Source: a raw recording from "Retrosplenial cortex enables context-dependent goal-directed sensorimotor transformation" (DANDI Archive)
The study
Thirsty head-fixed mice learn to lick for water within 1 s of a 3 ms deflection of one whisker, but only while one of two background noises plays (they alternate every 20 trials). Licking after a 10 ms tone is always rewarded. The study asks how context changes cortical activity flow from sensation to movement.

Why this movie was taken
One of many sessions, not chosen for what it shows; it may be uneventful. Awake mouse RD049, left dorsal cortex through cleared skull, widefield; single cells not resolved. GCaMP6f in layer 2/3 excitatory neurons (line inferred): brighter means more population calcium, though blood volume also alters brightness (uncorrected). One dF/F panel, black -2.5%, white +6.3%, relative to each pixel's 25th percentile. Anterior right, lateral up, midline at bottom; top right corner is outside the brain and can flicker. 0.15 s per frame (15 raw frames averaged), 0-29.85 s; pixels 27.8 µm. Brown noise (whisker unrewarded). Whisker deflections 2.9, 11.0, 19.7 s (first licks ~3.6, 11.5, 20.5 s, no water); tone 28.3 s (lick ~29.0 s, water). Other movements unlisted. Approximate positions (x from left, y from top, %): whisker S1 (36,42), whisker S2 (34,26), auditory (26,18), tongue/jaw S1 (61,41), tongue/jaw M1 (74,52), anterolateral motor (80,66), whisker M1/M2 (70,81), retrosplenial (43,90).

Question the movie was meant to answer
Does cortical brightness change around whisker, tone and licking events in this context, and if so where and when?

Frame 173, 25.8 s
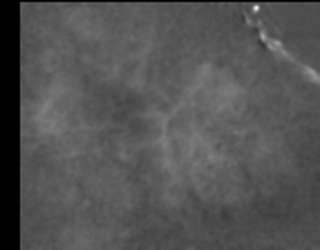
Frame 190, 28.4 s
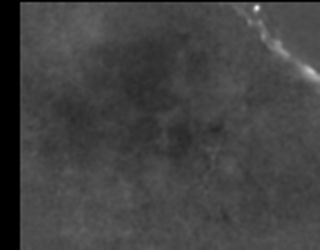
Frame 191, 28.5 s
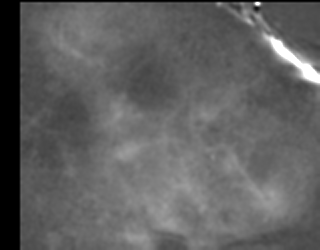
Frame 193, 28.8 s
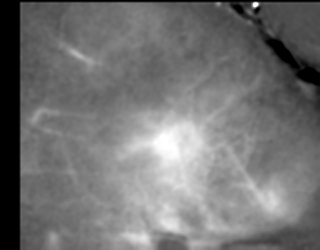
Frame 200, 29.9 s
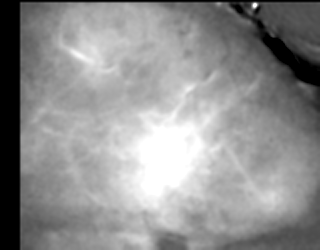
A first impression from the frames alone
A small recurring node beside whisker S1 lights up in quiet periods and early in the response to both touch and tone. Seen: a compact patch at nearly the same place stands out at 3.1-3.5 s and 11.3 s after touch, at 28.5 s after the tone (when forelimb cortex is not yet prominent), and with no listed event at about 15.3, 16.2 and 17.9 s. Patches at 2.5 and 7.7 s lie slightly more medially and may be neighbours. By 28.8 s an elongated bright arm joins it to the forelimb focus. The notes mention these patches separately and do not link them as one node. Established: medial barrel, trunk/shoulder and rostral parietal areas meet near here. Inference: it could be an association or body-representation node that becomes active early in different response states.

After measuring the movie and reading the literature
Small recurring cortex patch, early lead not established
In one mouse, a half-millimetre patch of cortex beside the whisker area brightened in all four stimulus responses of one recording and also on its own, but whether it truly comes on before neighbouring limb cortex could not be established, and it is probably ordinary body-sensing cortex active when the mouse moves.

The tests that would decide whether this patch leads (full-rate frames over many trials, body video, somatotopic maps) could not be run. The available test of whether its place is special in another session of the same mouse came out average. The claims below concern one mouse.

The patch itself is real. In this movie a compact spot about 0.4-0.6 mm wide, 1.4 mm medial to the marked whisker S1 centre, joins 4 of 4 stimulus responses and also lights without a listed event. The best case, 15.75-16.2 s, is round, off-vessel, brief and free of brain-edge movement. Similar spots recur within 0.3-0.4 mm in 1 of 1 other session of this mouse, are not clear in 3 of 3 other GCaMP mice, and are absent in the 1 GFP mouse. I take the best events as calcium activity.

The list of times mixes different things. The 17.9 s patch follows a vessel, and 2.5 and 7.7 s are neighbouring foci 0.3-0.75 mm away. The front half of the bright arm at 28.65 s follows a vessel branch.

Is it early? By half-rise it precedes the main forelimb region in 5 of 6 responses, by 8-92 ms, and not in the sixth. With a fixed 1% threshold it does so by more than 10 ms in only 2 of 6, and in one of these forelimb cortex was already active. All values are below the 150 ms frame, regions that peak sooner gain an artificial lead, and 12-49% of imaged cortex is earlier still. A lead is possible and unproven.

Brain-edge steps accompany the onset in 4 of 4 responses, which suggests a shared movement, though cause was not tested. Against this, in the other session the spot appeared in the stimulus frame in 2 of 2 touches with a still edge, one without licking. This movie shows it in 0 of 3; 2 of 5 has a post hoc chance near 0.04. A touch-evoked component therefore remains open.

I favour a trunk, posteromedial barrel or A/RLa representation. Spontaneous motifs matching body maps (PMC7026117), a whisker-responsive RLa (PMC12436497), touch and sound responses in area A (PMC5958066), and movement-linked activity in licking tasks (PMC7332290) are known. The passages read of the source paper do not describe the patch. What is left as new is modest: a single-mouse example with an untested possible lead.

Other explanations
1. Haemodynamic or between-vessel brightness: clear for 17.9 s, part of the arm, and late frames 140-153. Against as full account: the 15.75 s event is off-vessel and fast; 0 in 1 GFP movie, though that is another mouse with another vessel pattern. About 10%.

2. Brain-motion artefact: edge steps and surface lines coincide with 4 of 4 response onsets. Against: quiet events have a still edge. About 4% as full account; it may shape the response-frame patches.

3. Multisensory early node: for, half-rise precedes forelimb ROI A in 5 of 6 responses. Against, only 2 of 6 by more than 10 ms with a fixed threshold, reversed in the other session's touch, many areas earlier, movement concurrent. About 10%.

4. Direct touch-evoked response of a medial barrel/RLa focus: for, 2 of 2 touches in the other session; against, 0 of 3 in this movie in the stimulus frame, the marked whisker S1 had not risen in those frames, and 15.75 s had no stimulus. It is a variant of the best explanation.

5. Several neighbouring foci grouped by eye: supported by the 0.3-0.75 mm scatter; compatible with all above.

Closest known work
Nearest opened: PMC7026117 (passages). Voltage-dye imaging finds spontaneous motifs matching forelimb, hindlimb and whisker evoked maps, under anaesthesia and in quiet wakefulness. Same: recurrent spontaneous activation of somatosensory representations. Differs: method, no trunk or posteromedial patch, no licking task.

PMC12436497 (opened, passages): widefield calcium imaging with an area map of S1 trunk, barrel, A and RL; anterior RL (RLa) responds to whisker stimulation. Same: a whisker-responsive focus beside barrel cortex. Differs: mapped by stimulation; no task.

PMC5958066 (opened, passages): area A neurons between barrel cortex and V1 respond to touch and auditory cues. Same: touch and sound nearby. Differs: cellular, naive mice, not shown to be this patch.

PMC7332290 (opened, passages): widefield GCaMP in a licking task, with limb and facial cortex linked to tongue, whisker and hindlimb movement. Differs: no compact posteromedial patch.

Abstract only: PMC8324299 (widespread movement-related activity), PMC5328594 (spontaneous mesoscale motifs).

Left as new: only the single-trial description of this patch in one mouse, and an untested possible lead.

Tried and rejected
Vessel overlay: rejected the 17.9 s patch and part of the arm. Half-rise lead: 5 of 6 for ROI A, but not kept as evidence of lead because a fixed threshold gives 2 of 6 and values are below one frame. Hot-spot claim: kept only for this movie; the other session did not confirm it. My own first argument that the patch does not respond to touch without licking was withdrawn: although it later fell, it had risen in the stimulus frame. Seed correlation with global signal removed: local halo also in GFP, so not used. No-stimulus trial of the other session: no sustained patch, n = 1.

Processing: averaging 15 raw frames hides order within 150 ms and can turn amplitude differences into apparent leads. Percentile baseline and smoothing cannot by themselves make a brief round off-vessel spot. Lack of haemodynamic correction does create vessel-shaped patches. The excerpt is 3,000 of 312,757 raw frames, so counts are not session rates.

